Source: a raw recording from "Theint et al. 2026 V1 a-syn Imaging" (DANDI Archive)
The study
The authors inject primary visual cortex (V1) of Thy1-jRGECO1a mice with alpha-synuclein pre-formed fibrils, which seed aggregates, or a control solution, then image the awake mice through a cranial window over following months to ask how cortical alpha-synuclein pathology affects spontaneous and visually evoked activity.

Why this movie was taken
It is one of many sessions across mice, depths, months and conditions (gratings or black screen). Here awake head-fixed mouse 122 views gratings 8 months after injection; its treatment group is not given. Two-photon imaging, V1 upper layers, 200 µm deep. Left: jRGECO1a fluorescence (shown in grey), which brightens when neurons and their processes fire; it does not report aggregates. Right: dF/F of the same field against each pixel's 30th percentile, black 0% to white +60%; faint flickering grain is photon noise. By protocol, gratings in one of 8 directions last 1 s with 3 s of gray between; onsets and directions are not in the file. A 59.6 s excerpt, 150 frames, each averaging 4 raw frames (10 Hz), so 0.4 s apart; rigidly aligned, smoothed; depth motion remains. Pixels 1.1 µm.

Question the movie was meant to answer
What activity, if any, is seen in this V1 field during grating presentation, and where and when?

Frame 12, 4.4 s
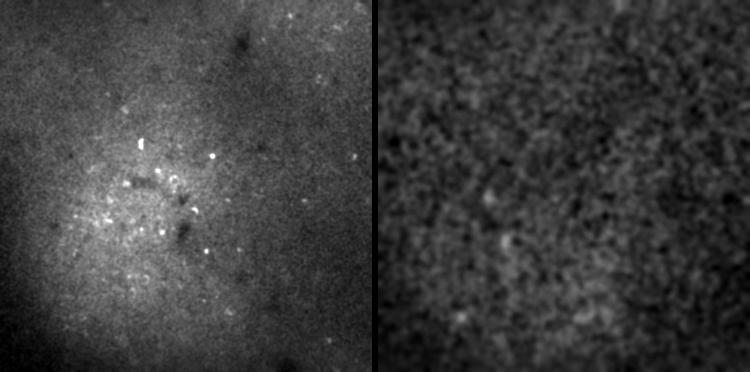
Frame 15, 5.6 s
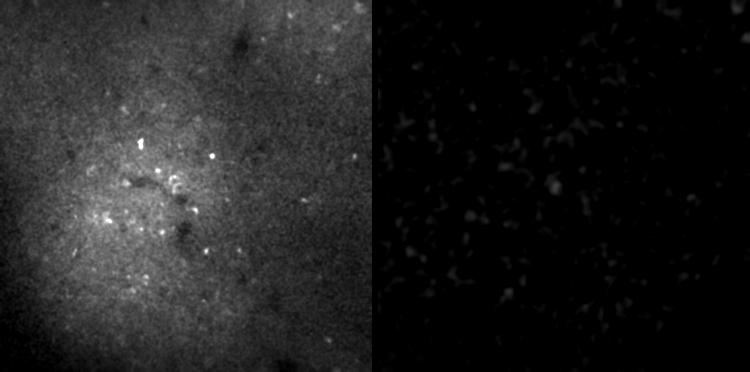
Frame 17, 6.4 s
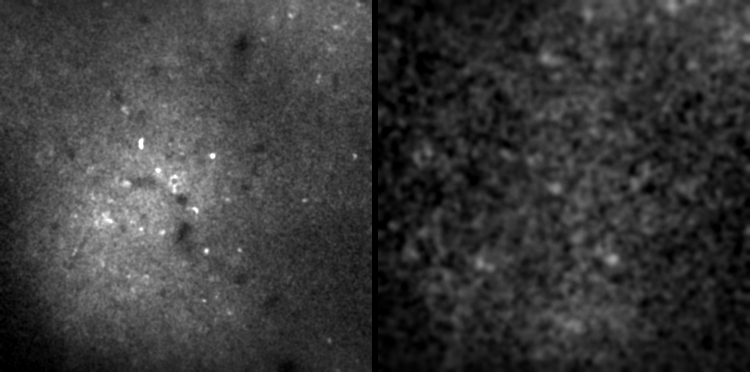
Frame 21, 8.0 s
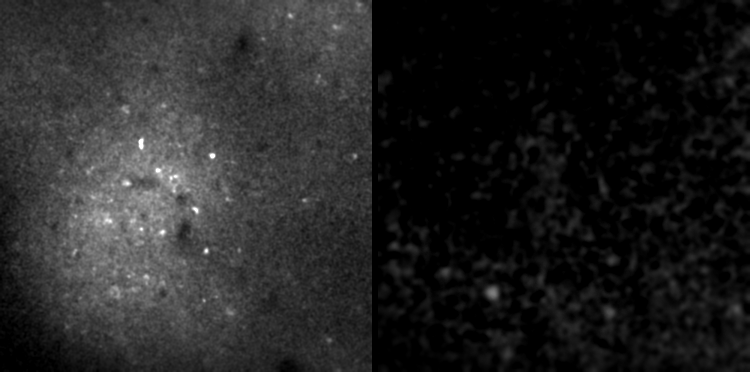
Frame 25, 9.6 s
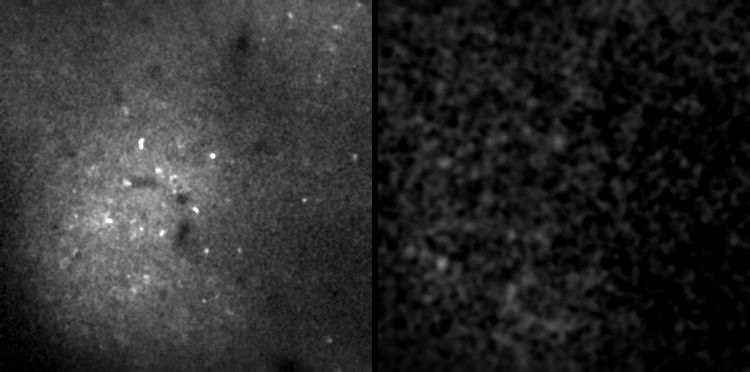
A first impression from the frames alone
A whole two-step sequence, in neuropil and in the same small sites, seems to replay 32 s later. Seen: at 6.8 and 38.8 s the close-ups show at least four active sites at matching positions: two below the cluster and two on its dimmer side. One of these dimmer-side sites is also active earlier in both episodes (4.8 s; 36.8-37.2 s). The neuropil course is similar too: a rise, a fall (5.6; 37.6 s), then a smaller rise with the group (6.4-6.8; 38.4-38.8 s). The notes report the local repeats separately; taken together they look like one ordered sequence. Inference: eight directions at 4 s each last 32 s, so a fixed order would bring back the same grating and could replay one direction's assembly, including one site active both early and late in the cycle. Against this, other groups (15.2, 23.6 s) have no clear partner 32 s later, and there is only one repeat.

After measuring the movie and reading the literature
Same brain spots light again 32 seconds later
In a mouse watching moving stripes, a few small spots in visual cortex lit up in nearly the same early-then-late order twice, 32 seconds apart, probably because the same stripe directions came round again, although the stimulus record needed to prove this is missing.

The test that would settle the cause cannot be run: the file has no stimulus times or directions. What follows is a single repeat in a one-minute excerpt.

V1 neurons prefer particular directions of motion. If eight directions run in a fixed order, 4 s each, the same neurons should fire again after 32 s. The first reader proposed this from two episodes.

The repeat of small sites is real. With dF/F recomputed locally, the most similar pair among 8,385 pairs of 4-s windows is frames 13-22 with 93-102, r=0.46, exactly 80 frames apart; the best pair elsewhere in time reaches 0.23. Three sites fire late and one early in both episodes, and none of the four passes z 5 at another time. A fifth fires early and late the first time, but weakly late the second (z 3.3). Lag 80 stays first under other smoothing and thresholds. It weakens when ten strong sites are dropped, and some sites appear in only one episode.

It is limited. Only 2 of 7 trial pairs match, and without frames 9-27 the peak is gone. The permutation test gives p=0.03-0.04 at the predicted lag but 0.33 if any trial lag is allowed. The neuropil does not replay specifically: removing its usual 4-s course cuts its 32-s similarity from 0.31 to 0.04.

Other movies divide. Mouse 285 has the same 32-s peak, with 6 of 7 trials best or second-best matched eight trials later. The other 3 of 4 grating movies do not, although an injected repeat would have been found in 87-100 of 100 runs. All five grating movies show patterns locked to the 4-s trial; the one black-screen movie does not, but its power to detect a repeat was only 61 of 100.

Processing is unlikely to have produced this. Frames are not duplicated, shifts are small and key sites unsaturated. One trial is exactly ten averaged frames, so averaging limits timing to 0.4 s but does not create an 80-frame lag. The projection is a single plane. The excerpt holds under two cycles, so it can neither confirm nor exclude a session-long cycle. Slight depth motion remains.

The same gratings returning in a fixed order is the leading account (about 55%), with shuffled order or chance recurrence remaining. Direction tuning, stimulus order and an after-grating response are inferred. Cyclic gratings re-exciting the same V1 cells are known (PMC8397766), as are selective late responses (PMC4537103). The source paper could not be opened, and the treatment group is unknown, so nothing here bears on alpha-synuclein.

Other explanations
1. Shuffled order, with the same directions happening to fall 8 trials apart here: about 18%. For: 2 of 7 trial pairs match; 3 other grating movies lack the lag. Against: two consecutive trials both match at the same lag; mouse 285 has the same lag in 6 of 7. Still stimulus-driven.
2. Chance recurrence of a spontaneous or arousal-linked group: about 23%. For: a single repeat, p 0.03-0.04 at the chosen lag and 0.33 if lags are searched; no behaviour record. Against: exact lag, separate early and late sites, trial locking in grating movies only. Not excluded.
3. Movement, focus or processing artefact: about 3%. Against; robust to smoothing and threshold. Small motion in depth cannot be fully excluded.
4. Internally generated replay: about 1%. It would need recurrence without the stimulus; not testable here, and the black-screen clip has weak power (61 of 100).

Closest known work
Nearest: PMC8397766 (opened at passages): awake mouse V1, two-photon, 8 repeats of 12 grating directions presented in order (2 s on, 4 s gray); responsive neurons reproducible across trials and weeks. Same: cyclic gratings, recurring neurons. Differs: GCaMP6s, 12 directions, known timing, no fibril study. What is left as new: nothing in biology; only a hint about stimulus order in two deposited sessions.
PMC4537103 (opened at passages): a flashed grating gives an early response and a later reactivation lasting about 2 s; the late response is orientation-selective and the same population is preferentially reactivated. Same: early then late. Differs: brief flash; here early and late sites mostly differ.
PMC8643497 (opened at passages): alpha-synuclein fibril model, somatosensory layer 2/3, spontaneous and whisking activity; no grating cycle in the passages seen.
PMC5519560 (not opened; abstract opening): neuropil responses to gratings more reliable than nearby cell bodies.
PMC11015011 (not opened; abstract opening): visually evoked ensembles in mouse visual cortex.

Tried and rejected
Neuropil as separate evidence of replay: rejected, mostly the 4-s rhythm of every trial. A clip-wide 32-s cycle here: rejected, gone without frames 9-27. Independent circular shifts as the null: each site keeps its own 32-s repeat, so it is conservative; its maximum (0.32) stays below 0.46. Slow drift as the source of the mouse 285 peak: the raw profile has a broad hump, but the peak stays first after high-pass. Pooling grating movies: lag 80 leads only because of two movies; without the main one it ranks 11th. A fixed order in every session: not supported; mouse 122 at 103 um has its best match at 2 trials (family-wise p=0.018) and mouse 123 shows no reliable lag. Low power as the whole reason for the negative grating movies: not supported for a repeat of this size (87-100 of 100 found).

